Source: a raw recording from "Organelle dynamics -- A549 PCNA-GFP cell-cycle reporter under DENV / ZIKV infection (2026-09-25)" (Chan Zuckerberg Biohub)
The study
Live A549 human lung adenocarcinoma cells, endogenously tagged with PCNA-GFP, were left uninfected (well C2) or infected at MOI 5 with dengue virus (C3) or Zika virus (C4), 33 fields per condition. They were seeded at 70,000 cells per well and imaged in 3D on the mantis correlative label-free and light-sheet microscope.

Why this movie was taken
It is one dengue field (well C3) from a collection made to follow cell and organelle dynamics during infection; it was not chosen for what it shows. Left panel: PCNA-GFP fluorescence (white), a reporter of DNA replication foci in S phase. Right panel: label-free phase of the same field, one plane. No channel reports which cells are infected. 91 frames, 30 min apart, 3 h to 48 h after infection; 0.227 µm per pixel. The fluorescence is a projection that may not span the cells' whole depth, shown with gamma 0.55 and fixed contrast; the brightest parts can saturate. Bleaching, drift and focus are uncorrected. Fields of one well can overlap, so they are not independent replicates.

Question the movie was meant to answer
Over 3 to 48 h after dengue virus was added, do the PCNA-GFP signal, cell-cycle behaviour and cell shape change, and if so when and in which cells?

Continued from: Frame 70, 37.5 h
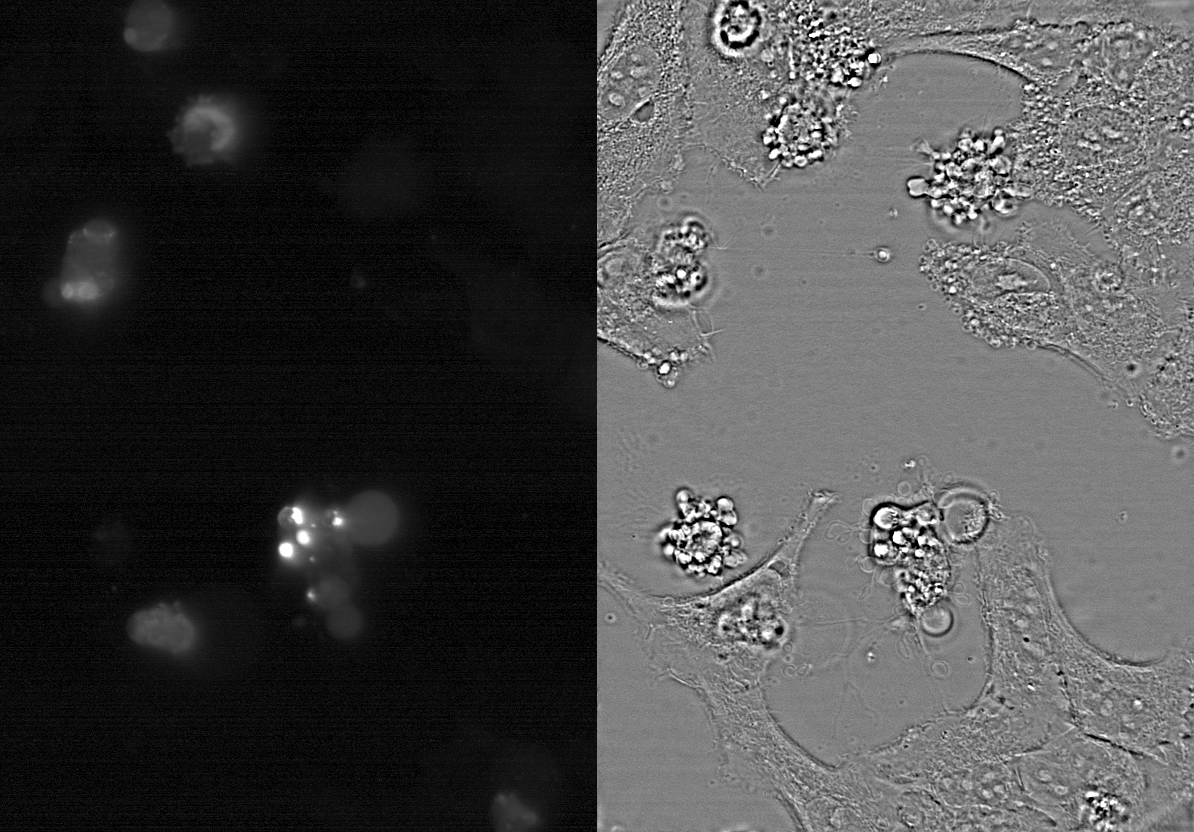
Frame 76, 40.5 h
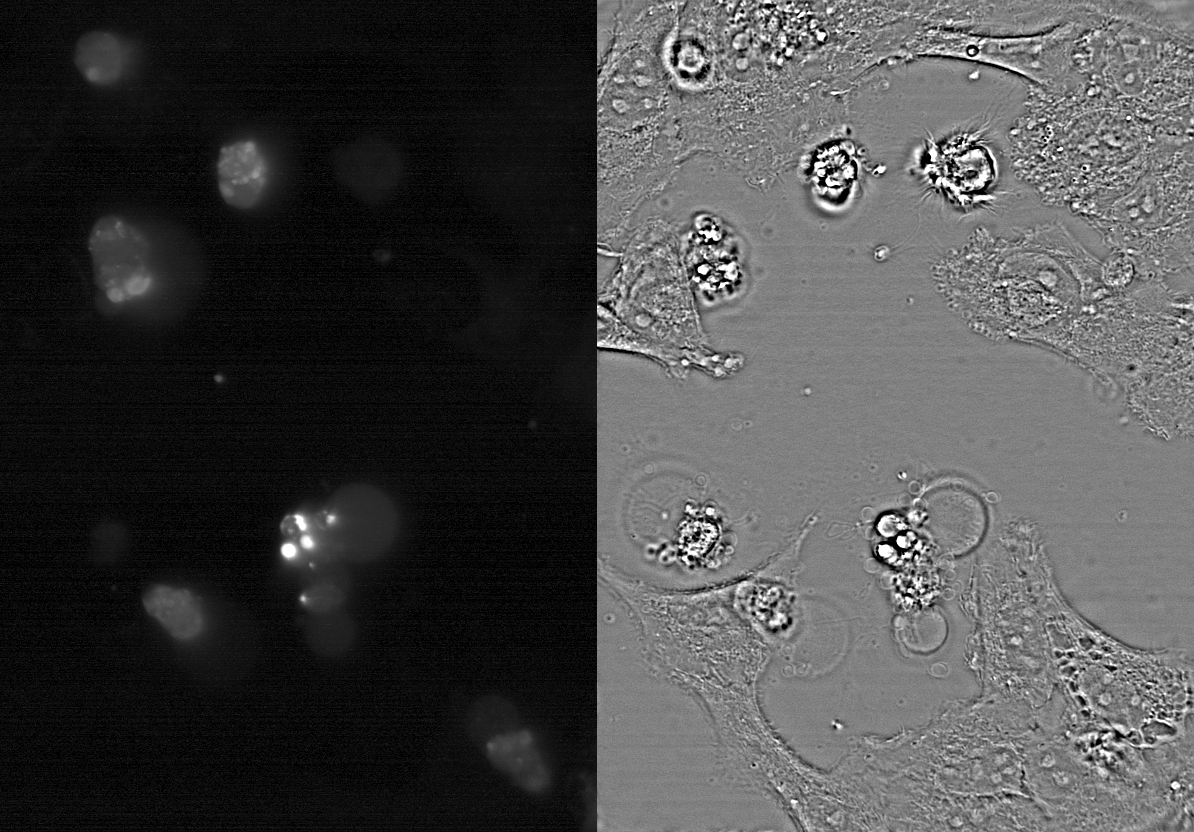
Death is now moving through its later stages, while at least one spread cell begins to vacuolate. In the last labelled survivor, the curved PCNA patch gives way by 38 to 39 h to a mottled signal across the blebbing ball. From 39.5 h the cell shrinks, its blebs mostly gone, and PCNA sits in many small clumps. These are probably apoptotic nuclear fragments rather than replication foci. The barely labelled upper-island cell that blebbed at 36.5 h likewise contracts from 39 h onto radiating retraction fibres.

The lower, formerly vacuolated cell inflates a thin, wide balloon by 38 h, about 3.5 h after collapse, consistent with secondary necrosis. A faint PCNA-filled halo appears beside the left-hand upper dead cell by 38.5 to 39 h. The older balloon below enlarges while its PCNA dims, through dilution or leakage.

Between 39.5 and 40 h, a lower-right cell abruptly fills with large vacuoles while still attached. Two earlier cells lost such vacuoles before dying but a third went on to divide, and some uninfected cells vacuolate too, so this need not foreshadow death. No mitosis is evident in this interval.

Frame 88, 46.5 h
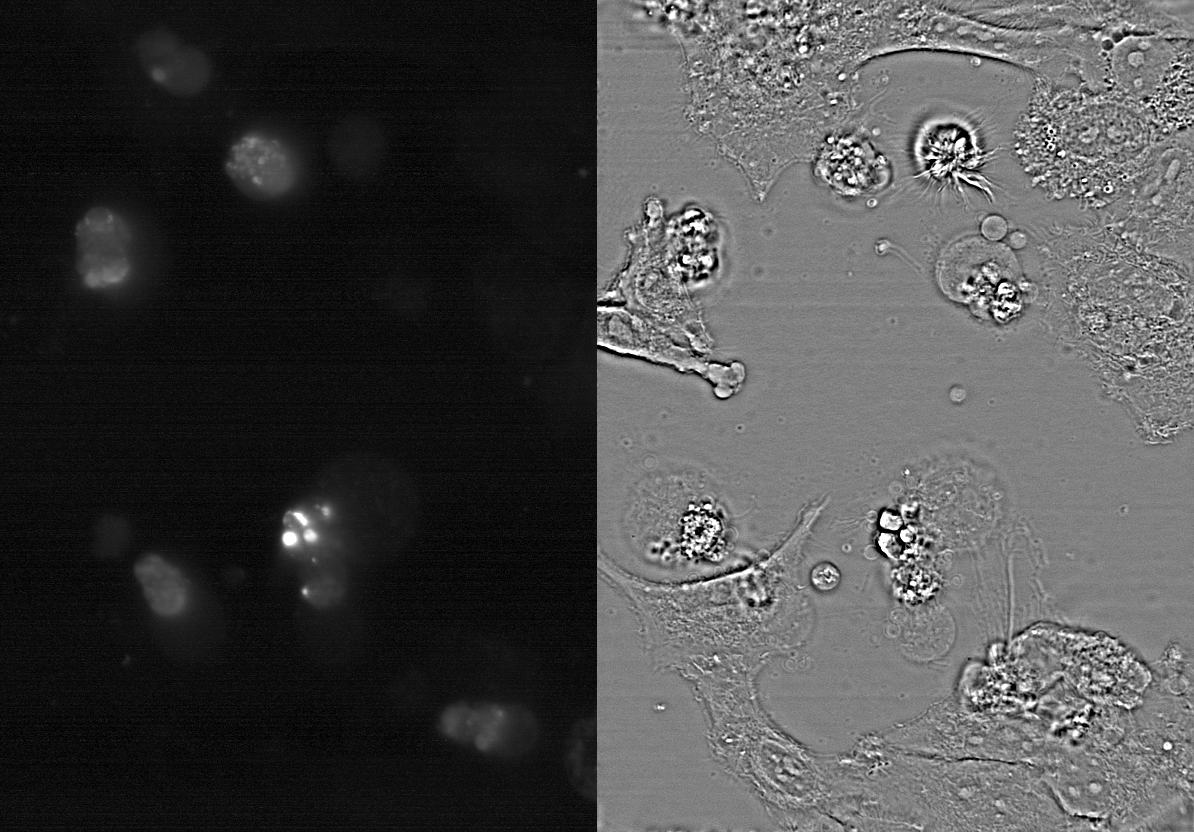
Death continues among the barely labelled cells, although at least one neighbour still enters mitosis. The once bleb-fringed cell at the edge of the right-hand island, still carrying its granular mass beside the nucleus, contracts at 41 h, is a collapsed remnant by 41.5 h and balloons by 45 h. It had smoothed and stayed spread for hours, so that recovery was only a reprieve, and it lacked the large vacuoles seen in others, so vacuolation is not a necessary prelude. A spread upper-island cell erupts into blebs by 42 h.

The vacuolated lower-right cell draws in sharply at 43.5 h with vacuoles still packed around its nucleus, loses them by 44 to 44.5 h and stays contracted without clear blebbing. Its elongated neighbour, free of large vacuoles, collapses into a blebbing mass at 45.5 h and leaves long retraction fibres on the vacated substrate.

A lower-edge cell is round on fibres at 42.5 h and flattened again by 43.5 h, probably having divided, though daughters are unresolved.

In the lower dead labelled cell, the balloon's sharp rim softens and its PCNA fades while the spheres stay bright. Soluble PCNA is probably leaking through a ruptured membrane, leaving a condensed, trapped pool. Dengue remains possible, but unproven.

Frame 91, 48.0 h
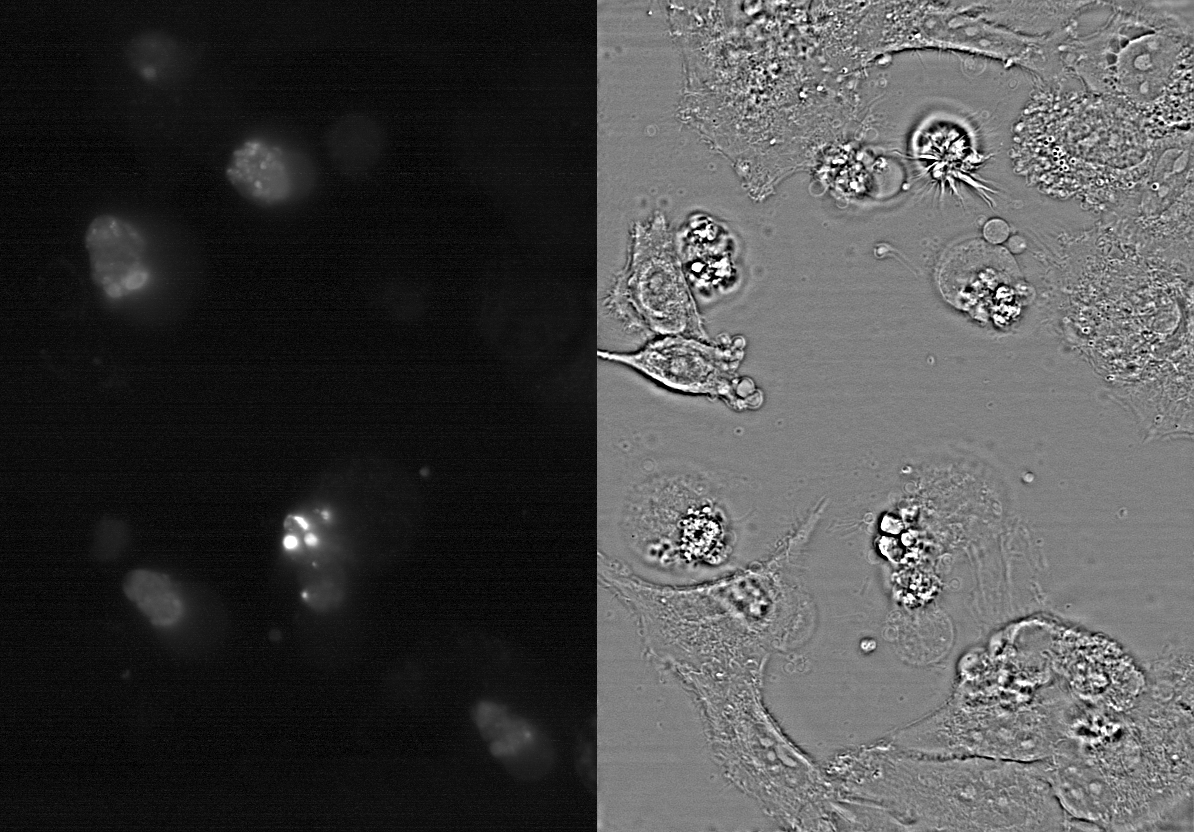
Late death continues without visible mitosis. The last labelled survivor, shrunken since 39.5 h, begins to swell: a smooth balloon emerges beside her granular body at 47 h and persists to 48 h, about 10 h after collapse. This fits secondary necrosis as her membrane fails, though PCNA clumps remain, probably trapped in nuclear fragments. The lower dead cell's bright spheres hardly change.

Two barely labelled cells at the left edge stay attached and nucleated, but are narrow; one carries a persistent bleb cluster at its tip. They are stressed and may be dying; an earlier bleb-fringed cell smoothed its edge but died about 8 h later. The formerly vacuolated lower-right cell remains contracted and lobed, pressed against its collapsed neighbour.

By 48 h the six labelled cells present after the divisions have all collapsed, from G1-like, S and G2-like states, while many barely labelled neighbours remain spread. Replication and division continued before death spread, which argues against an immediate general cycle block. Uninfected fields imaged the same way keep nearly all their labelled cells to 48 h, so light and culture stress alone fit poorly; without an infection marker, dengue is the likelier cause but not shown in any one cell.

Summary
PCNA-GFP marks the clamp that holds polymerases on DNA, so it gathers into foci where a nucleus replicates and spreads out in G1 and G2. Four labelled A549 cells cycled at first. Two lost their late-S foci and, after a G2-like interval of 1 to 1.5 h, divided, giving daughters by 12 h and 15.5 h. The other two kept replicating, with an abrupt lull and return of foci. All six labelled cells then present collapsed: the lower sisters between 19.5 and 22 h, both undivided cells at 24.5 h, and the upper sisters at about 25 h and 37.5 h. They blebbed and packed PCNA into clumps or spheres, consistent with apoptosis; several later ballooned as in secondary necrosis, their soluble PCNA spreading and fading. Some cells gathered a granular mass that indented the nucleus. Barely labelled cells vacuolated from 23 h and died from 31.5 h, while others still entered mitosis until about 42.5 h. Many remained spread at 48 h.

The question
Partly answered. PCNA signal, cycling and shape all change. Replication and division continue early (9 to 18.5 h). The lower undivided cell holds diffuse PCNA for about 6 h before dying, longer than the 2 to 4.5 h from last foci to mitosis in three uninfected nuclei, which suggests G2 delay. The last survivor shows no S phase for 22 h, but uninfected daughters can stay focus-free for more than 19 h, so G1 arrest is not needed. Death begins at 19.5 h, takes five of six labelled cells by 25 h, and involves barely labelled cells from 31.5 h. In three uninfected fields imaged the same way, only one labelled cell was seen to die (44 h), whereas two further dengue-well fields also lose many cells. Light or culture stress alone therefore fits poorly and dengue is the likelier cause, but infected cells are unmarked, each condition is a single well, fields of one well may overlap, and a few related cells cannot give rates.

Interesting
1. Replication foci vanished and returned in both undivided nuclei (13.5 to 16 h; 15 to 18.5 h). Outlines stayed sharp and the two lulls were out of step, so a focus shift is unlikely; clamps probably unloaded during a checkpoint pause. One nucleus in another dengue field did the same (39 to 41.5 h), but none of eleven followed in uninfected fields. Confidence is moderate. EdU pulses, a phospho-Chk1 stain and dengue NS3 would test it.

2. A granular mass beside the nucleus, poor in PCNA in the labelled survivor, bent nuclei into crescents or lenses. A barely labelled cell had one by 23 to 26 h and died at 41.5 h; the survivor's PCNA-poor area was present from about 19 h, visibly granular from 28 h, and she died at 37.5 h. No clear equivalent appeared in the uninfected frames compared. Perinuclear ER replication compartments of flaviviruses, which in Zika infection form from about 16 h (PMC10754076), fit, but identity is a guess. ER and NS3 staining would test it.

3. Vacuoles were lost before collapse in two barely labelled cells (29.5 then 34.5 h; 36 then 36.5 h) and before contraction in another (44 to 44.5 h), but a fourth cleared them by 33.5 h and divided at 34 to 34.5 h. Others died without large vacuoles, and uninfected cells can vacuolate, so vacuolation alone does not predict death. Lysosome and ER markers would show its origin.

